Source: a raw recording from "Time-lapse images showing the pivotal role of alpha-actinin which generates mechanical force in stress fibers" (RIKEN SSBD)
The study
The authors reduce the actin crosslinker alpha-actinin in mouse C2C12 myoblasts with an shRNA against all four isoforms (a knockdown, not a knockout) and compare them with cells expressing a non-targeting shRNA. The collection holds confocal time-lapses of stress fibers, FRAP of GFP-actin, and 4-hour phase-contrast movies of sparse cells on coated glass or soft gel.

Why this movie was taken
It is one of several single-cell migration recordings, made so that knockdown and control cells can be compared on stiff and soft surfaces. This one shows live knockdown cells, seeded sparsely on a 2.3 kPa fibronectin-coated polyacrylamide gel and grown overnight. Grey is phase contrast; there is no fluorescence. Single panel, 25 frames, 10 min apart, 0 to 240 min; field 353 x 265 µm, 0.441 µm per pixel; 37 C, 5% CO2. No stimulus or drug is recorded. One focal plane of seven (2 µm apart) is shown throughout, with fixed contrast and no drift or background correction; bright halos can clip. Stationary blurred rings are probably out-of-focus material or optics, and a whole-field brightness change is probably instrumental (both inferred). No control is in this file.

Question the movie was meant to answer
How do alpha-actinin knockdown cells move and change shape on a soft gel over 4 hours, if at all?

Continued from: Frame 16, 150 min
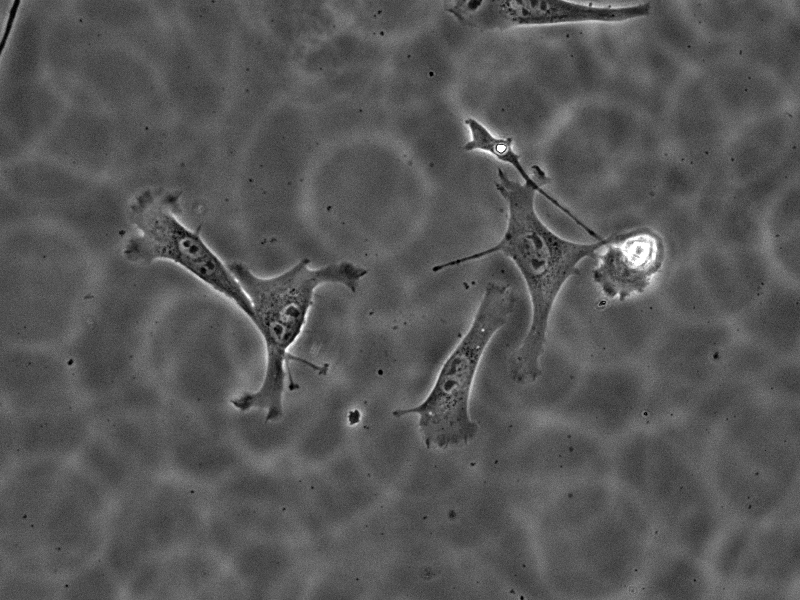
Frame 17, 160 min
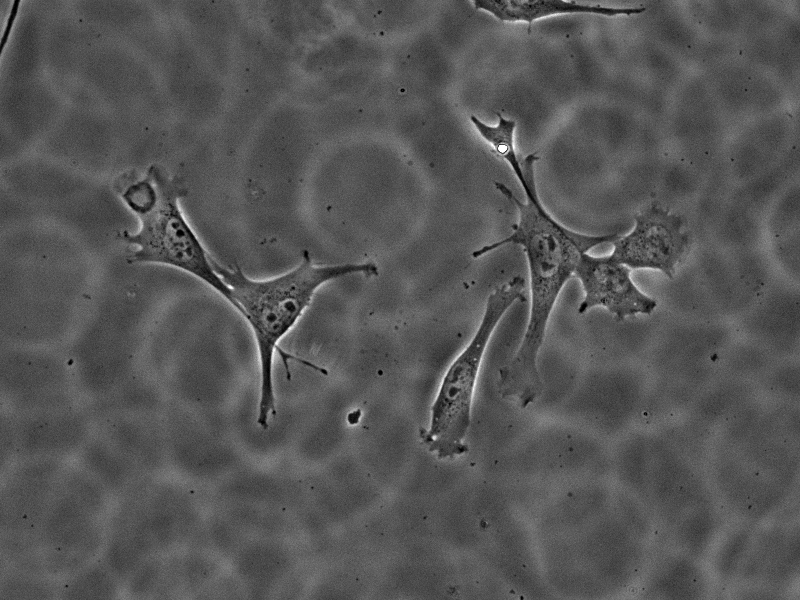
The newest daughters have completed respreading and are pulling apart. Within 10 min the tall, phase-bright sister has flattened as well, and both now carry broad, toothed sheets with patchy, reformed-looking nuclei roughly 23 µm apart. Spreading was unequal but quick, as in the earlier pairs, so depletion still permits adhesion to rebuild on this gel. Their long process keeps its foot but now bows along the four-armed cell's edge, so it probably sticks to, or is pulled by, that neighbor.

The four-armed cell's opposite arm pulls in by about 20 µm as its nucleus moves another 6 µm toward the daughters, supporting polarization, although its lower arm also extends about 13 µm.

The outer left daughter has formed a dark ring about 15 µm wide in its front sheet, possibly a circular dorsal ruffle; a large vacuole or overlying debris is not excluded. Its neighbor's forked foot collapses into a single thin stalk, while the inner left daughter withdraws its side spike.

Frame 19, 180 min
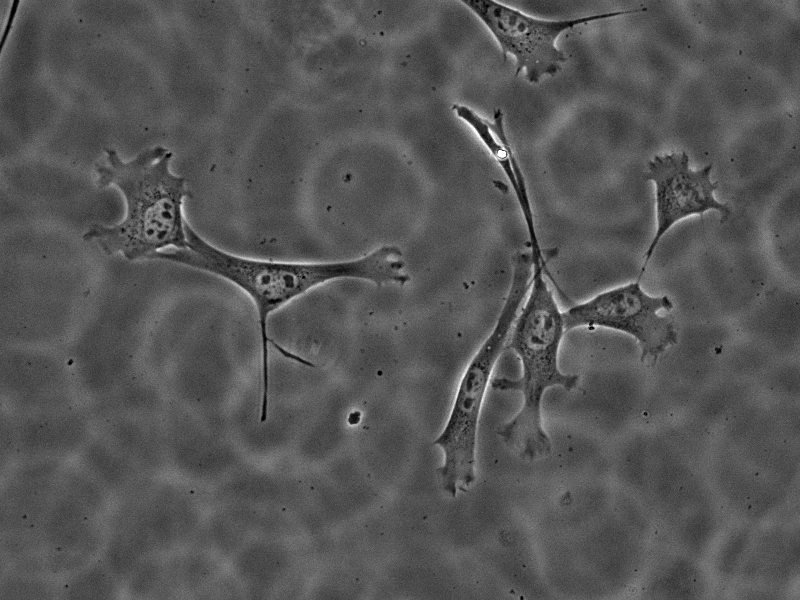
The newest daughters crawl apart, each behind a toothed front, stretching the link between them. Their nuclei separate from about 23 to 58 µm, steadily over the 20 min, and only a tapered thread remains, perhaps an intercellular bridge or a retraction fiber, so abscission is still unproven.

The four-armed cell polarizes along its lower arm, not toward the newborn pair as its earlier drift suggested. It first withdrew its side spikes, then its nucleus moved about 32 µm, nearly twice as fast in the second half, behind a lengthening front. Losing competing anchors probably freed it; its rear draws out beside the daughters' process, where overlap hides ownership.

The outer left daughter's dark ring vanished within 10 min, favoring a circular dorsal ruffle over a vacuole. At 170 min a fainter, smaller ring, about 9 µm wide, appeared in the front of the faster newest sister and was gone 10 min later, so the behavior may not be limited to one cell. The outer daughter's front then broadened into lobes with a smooth concave edge, while its neighbor widened a fan and thinned its stalk. The cell entering from above also advances behind a ragged fan. Depletion therefore leaves repolarization possible.

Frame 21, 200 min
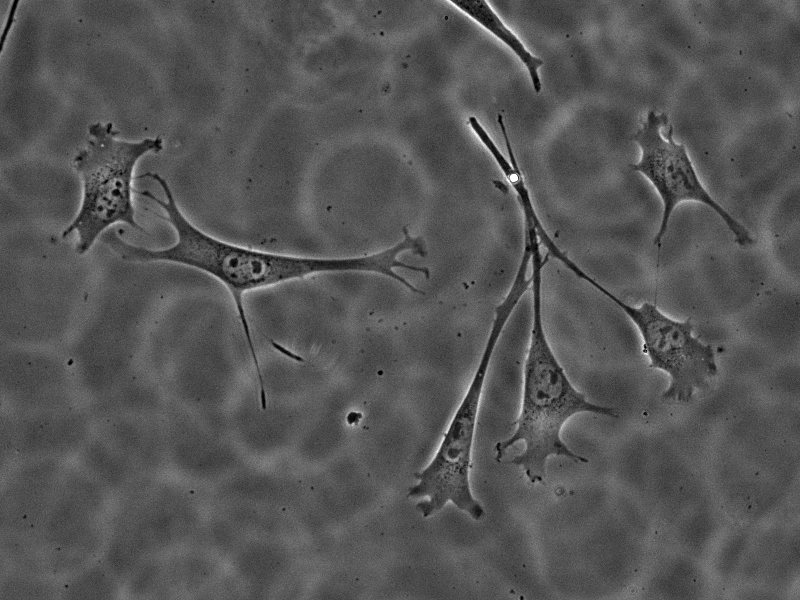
The cells are dispersing, and contact again fails to hold them. The outer left daughter's nucleus moves about 24 µm away from its neighbor, mostly in the first 10 min, and their overlap parts into fine strands, probably retraction fibers. A second dark-rimmed ring appears in its front at 190 min and is gone by 200 min, which supports recurrent circular dorsal ruffling. As the neighbor's body moves off its thinning stalk, its side spike tears free and stays on the gel as a stranded fragment, so here adhesion outlasted the connection to the cell.

At the shared process, three cells fan apart, their nuclei moving about 22-26 µm behind toothed fronts while their rears stretch into long tails. The shared process now runs into the rear of the nearer newest daughter, which makes it probably hers, although the crossing stays tangled. Its foot has narrowed and slipped about 8 µm, probably losing grip as she pulls. Her sister is about 75 µm away, and their link is now a barely visible thread, so abscission is still unproven.

The cell from above has reversed: its fan has collapsed into a narrow shaft and its nucleus has left view. Polarity in these cells can therefore be reversed as well as gained.

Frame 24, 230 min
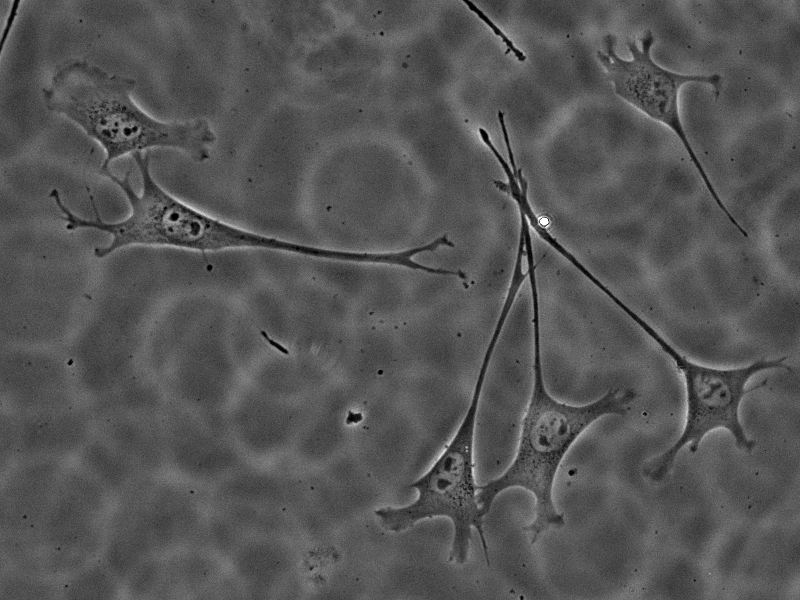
The newest sisters have parted, and the cells repeatedly move fastest as an opposing attachment lets go. The sisters' thread vanished within 10 min, as one withdrew the spike that held it. She then narrowed, and her nucleus moved about 35 µm, two-thirds of it in the next 10 min, behind a spiky front and long tail. The bridge, if it was one, is probably cut, but a broken retraction fiber would look the same.

The outer left daughter's nucleus advances about 28 µm, fastest as her lower tail releases. Her neighbor's stalk collapses to a beaded thread while his nucleus moves about 14 µm, then slows; his arms reach her again.

The other newest sister slows from about 16 to 6 µm per 10 min as her front splits into arms with concave edges. Her process straightens and its swelling drains, probably under tension. The two older cells' fronts now meet. Alpha-actinin depletion still permits traction, but these cells' migration remains intermittent.

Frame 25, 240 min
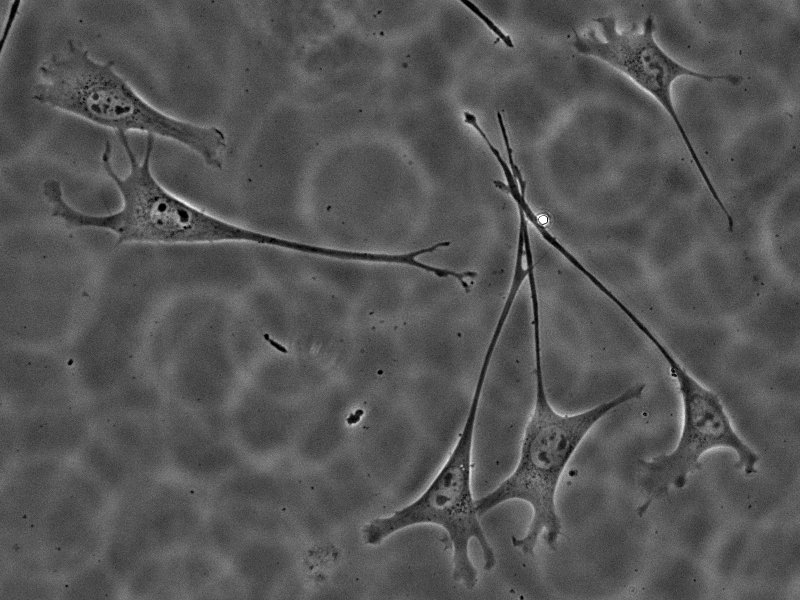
Every cell keeps moving as the recording ends, and the newest sister with the long process speeds up again as an opposing arm lets go. Her upper arm has gone, her body narrows, and her nucleus advances about 12 µm behind a broad, ragged front, so 230 min was a pause. At the tangled crossing, what is probably her rear foot extends about 10 µm the other way, so her tail still protrudes. Her sister moves about 10 µm while her tail tip slips only about 7 µm.

The outer left daughter advances about 13 µm, keeping strand-like contact with her neighbor. The two older cells creep about 7 µm; one side arm narrows to a cord, probably under tension.

Over four hours, these depleted cells completed three divisions and all six daughters respread, polarized and migrated intermittently on soft gel. Depletion therefore leaves these abilities intact, but whether it alters speed, tail release or shape needs the control.

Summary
These alpha-actinin-depleted myoblasts alternate between anchored, tensed shapes and short bursts of migration, and division interrupts this cycle. At 0 min, three spread cells held the gel through long processes. All three withdrew, rounded and divided, appearing as paired daughters at 40, 50 and 130 min, each about 20 min after rounding. Each kept a process as a tether and divided within about 10 degrees of it, and the daughter on the tether respread first. Within 10-30 min the daughters had flattened into broad, toothed shapes, then pulled apart. The two older families met at 80 min but slid past each other, and later contacts between cells of different families were repeatedly made and broken. Cells often moved fastest as an opposing arm or tail let go, probably because myosin-driven pull was no longer balanced by that adhesion. One spike tore off and stayed on the gel by 200 min. By 240 min most cells had concave edges and long tails, three of them at least about 105-145 µm. Protrusion, adhesion and contractility therefore still work together, but stress fibers and forces were not visible.

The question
The movie answers partly. It shows clearly that these knockdown cells move and change shape: nuclei advanced up to about 23 µm in 10 min, with pauses and reversals, and the outer left daughter travelled roughly 80 µm along its path between 160 and 240 min. Bodies went from elongated (0 min) to round (20-50 and 110-130 min), broad and toothed (60, 160 min), then polarized and long-tailed (180-240 min). It cannot show what depletion changes. No control or stiff-surface cells are in this file, knockdown level is unknown, the six tracked cells come from three parents, and division explains much of the early remodeling. Two recordings of non-targeting control cells on the same gel also show long processes, tethered rounding and division, and respreading led by the tethered daughter, so none of these looks specific to depletion. Whether speed, tail length or tail release differs needs counting across many cells.

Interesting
1. A retained process may guide division. All three divisions aligned with one, and each tethered daughter spread first. Retraction fibers guide spindles and respreading in other cells (PMC7614879), and control cells here divide in the same way, so alpha-actinin loss is unlikely to create the pattern. Its cause here is only suggestive. Cut the process by laser at rounding, with labelled spindles, and compare division angle and spreading in knockdown and control cells.

2. Dark rings about 15 µm wide appeared in the outer left daughter's front at 160 and 190 min, each gone within 10 min; a fainter one, about 9 µm wide, crossed a newest sister's front at 170 min. They may be circular dorsal ruffles, which elsewhere close into macropinosomes (PMC5481797). I am moderately confident. Image an F-actin probe with fluorescent dextran every few seconds and count rings in knockdown and control cells.

3. Three tails, one from each of the three families, still converged on one crossing at 240 min while their cells fanned apart. The tails may adhere to each other, or share a sticky patch of gel or deposited matrix. Confidence is low, since overlap hides which tip belongs to which cell. Label cells differently, stain fibronectin and cadherins, and track beads in the gel to see where the tails pull.

